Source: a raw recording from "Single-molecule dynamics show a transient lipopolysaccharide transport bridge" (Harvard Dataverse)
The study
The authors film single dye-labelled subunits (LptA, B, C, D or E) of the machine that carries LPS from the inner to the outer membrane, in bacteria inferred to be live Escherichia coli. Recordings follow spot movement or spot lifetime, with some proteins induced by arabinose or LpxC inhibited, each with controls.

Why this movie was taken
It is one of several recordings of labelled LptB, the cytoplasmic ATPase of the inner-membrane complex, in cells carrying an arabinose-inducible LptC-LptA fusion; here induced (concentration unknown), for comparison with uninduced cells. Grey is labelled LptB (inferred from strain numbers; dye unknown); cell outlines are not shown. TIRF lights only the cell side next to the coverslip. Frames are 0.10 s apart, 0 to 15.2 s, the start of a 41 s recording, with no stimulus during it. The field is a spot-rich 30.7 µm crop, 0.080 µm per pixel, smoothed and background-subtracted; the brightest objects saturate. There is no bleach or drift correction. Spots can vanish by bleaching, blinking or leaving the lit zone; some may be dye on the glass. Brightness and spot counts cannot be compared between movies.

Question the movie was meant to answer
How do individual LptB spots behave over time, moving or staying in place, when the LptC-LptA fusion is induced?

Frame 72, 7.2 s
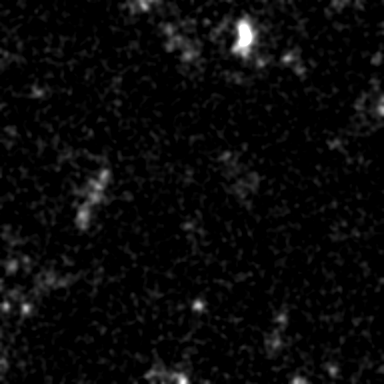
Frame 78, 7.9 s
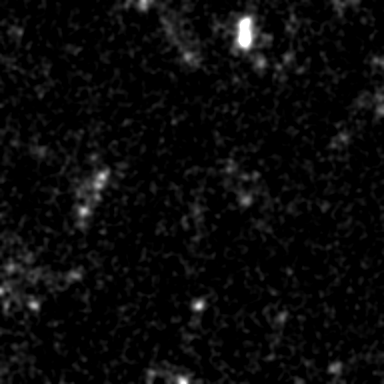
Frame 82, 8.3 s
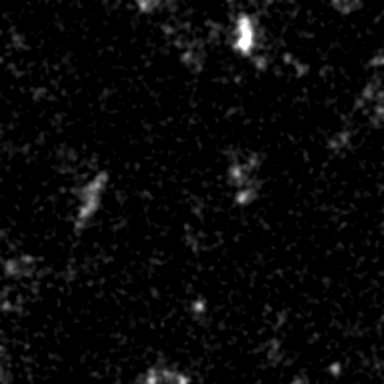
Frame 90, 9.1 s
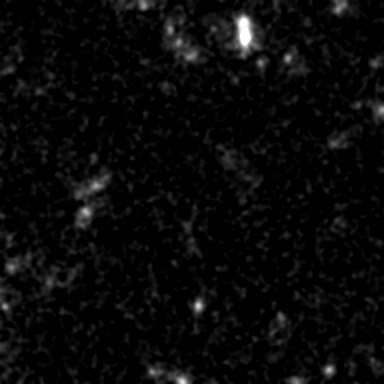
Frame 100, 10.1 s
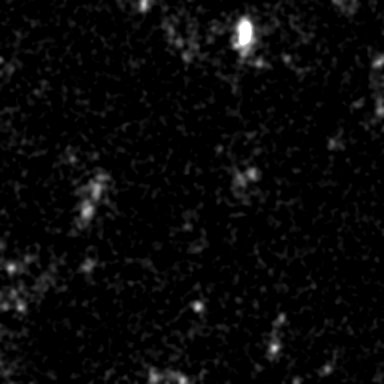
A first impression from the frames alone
An undescribed LptB spot appears to wander along one line, a better candidate for slow membrane motion than the two-focus cell event. In the sampled frames from 7.2 to 10.4 s, a compact spot sits in otherwise dark surroundings. By eye it stays near one position from 7.2 to 8.3 s, lies about 0.5 µm to one side from 8.7 to 9.5 s, shifts back about 0.3 µm at 9.9 s, and reaches about 1.3 µm from its furthest earlier position by 10.4 s. Across that line it varies by only about 0.2 µm. Spots at 0.5-0.8, 1.6-1.7, 4.0, 6.4 and 15.2 s fall on nearly the same line, over about 2 µm. Spread along one axis suggests a labelled LptB complex diffusing along a rod cell lying parallel to the border, with pauses. Because the surroundings are empty, swaps between neighbouring molecules are less likely here than in the crowded cells. The pauses followed by shifts could be one complex passing between held and free states. Several molecules lighting in turn along one cell remain possible, since only some frames were viewed and the crop cuts the area.

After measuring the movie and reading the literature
A spot parks, shifts, parks, then moves off
In one place in one movie, a glowing LptB spot stays put for about a second, reappears half a micrometre away within about 0.3 seconds, stays put again, then moves off and vanishes; this fits a membrane protein that is sometimes held and sometimes free, but one molecule replacing another during the first shift is not ruled out.

The weakest link comes first. If one LptB complex moved from the first resting place to the second, the light in between should be one spot on its way. In frame 83 one spot and two fixed sites fit equally well, and no synthetic swap looked like that; in frame 84 two sites fit better, as in 39% of synthetic swaps and 1.3% of sharp mid-way spots. A spot smeared by moving during the exposure could also do this, but that was not modelled. One molecule replacing another therefore stays open, at about one in three.

What is seen is a single event. A spot is present in every frame 72-103. It rests in frames 74-82, is 0.51 µm away by frame 85, rests until frame 97, then moves along the same axis, blurs, and is gone in frame 104. Scatter in the pauses is close to that of a stationary spot, which does not share the shift, so stage drift is excluded. Both pauses are equally bright; the moving end is nearly 30% dimmer. No simulation with one diffusion constant, free or confined, gave both pauses and the full range, although the event was chosen after viewing.

Processing is an unlikely source. Smoothing and enlargement act within each frame and a static background cannot move a spot; the fit window clears the crop edge. The 15 s excerpt and crop do limit the sample and hide any cell outline.

Elsewhere, the same filter flags 10 of 184 long tracks in four of five movies, most not clean. The one clean repeat is in an uninduced movie: rest, about four frames of travel, rest 0.86 µm away along a cell body. Its frames 23-25 matched none of 300 synthetic swaps, but fitted a sharp single spot poorly too, and frame 26 was swap-like; it also brightened from 164 to 222. So this behaviour cannot be credited to the fusion.

LptB powers LPS transfer into a bridge to the outer membrane, so a held-and-free reading is natural. The cause is untested: no bridge partner is imaged. The closest paper opened shows TolA losing mobility when linked to the outer membrane; TonB is confined without such a link being required. The source could not be opened, but its title calls the bridge transient. This is best kept as one ordinary, unproved example of expected behaviour.

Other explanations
1. Two or more molecules lighting in turn (about 35%). For: frame 84, the frequent new spots and the dimmer tail; my rough estimate is a 0.2 chance that a new spot starts within a frame of the first pause ending. Against: no dark frame, frame 83 unlike synthetic swaps, equal pause brightness, and the tail itself moves.
2. Dye on the glass (about 5%). For: no cell outline here. Against: a cell-like axis.
3. Drift, repeated frames or processing (under 1%). Against: stationary spot and distinct frames.
4. One diffusion state (about 2%). Against: checks. The event was picked after viewing.
Confinement by the cell envelope or crowding without a bridge is an alternative cause of the pauses, not excluded.

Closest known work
Nearest opened: PMC5852019 (passages): single GFP-TolA molecules in the E. coli inner membrane lose lateral mobility when colicin E9 links them to the outer membrane. Same kind of restraint; different protein, and diffusion compared before and after, not a switching track. Left as new: only this one LptB trajectory.
PMC12498426 (opened, passages): cites the source for bridge lifetime; no tracking of its own in those passages.
PMC5147803 (opened, passages): TonB and FepA tracked in live E. coli; TonB confined, perhaps by the peptidoglycan mesh. Supports the confinement alternative.
PMC9769973 (opened, passages): stationary and mobile pools of the secretion ATPase SctN; different machine.
PMC9114391 (search abstract only): stop-and-go movement of the mitochondrial TOM complex; different system.
PMC10842706 (source): not openable.

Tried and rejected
My earlier one-spot argument from frames 83-84 was withdrawn: the free spot had an advantage there even in plain pause frames (frame 80: rss 67,600 v 96,400). The fairer test gave the mixed result above. In the repeat, frames 23-25 matched 0 of 300 synthetic swaps but also at most 0.7% of sharp mid-way spots, and frame 26 was swap-like (14%); motion blur is a possible reason, not tested.
A broad filter flagged 26 main-movie tracks, mostly crowded; dropped. The stricter filter's other hits include gradual drifts and brightness changes such as 59 to 164. Induced and uninduced rates were not compared: spot-rich crops, few events. Not possible here: the uncropped 41 s recording, dye calibration, a cell image of this field. Attempts to read the source or an account of its tracking failed.

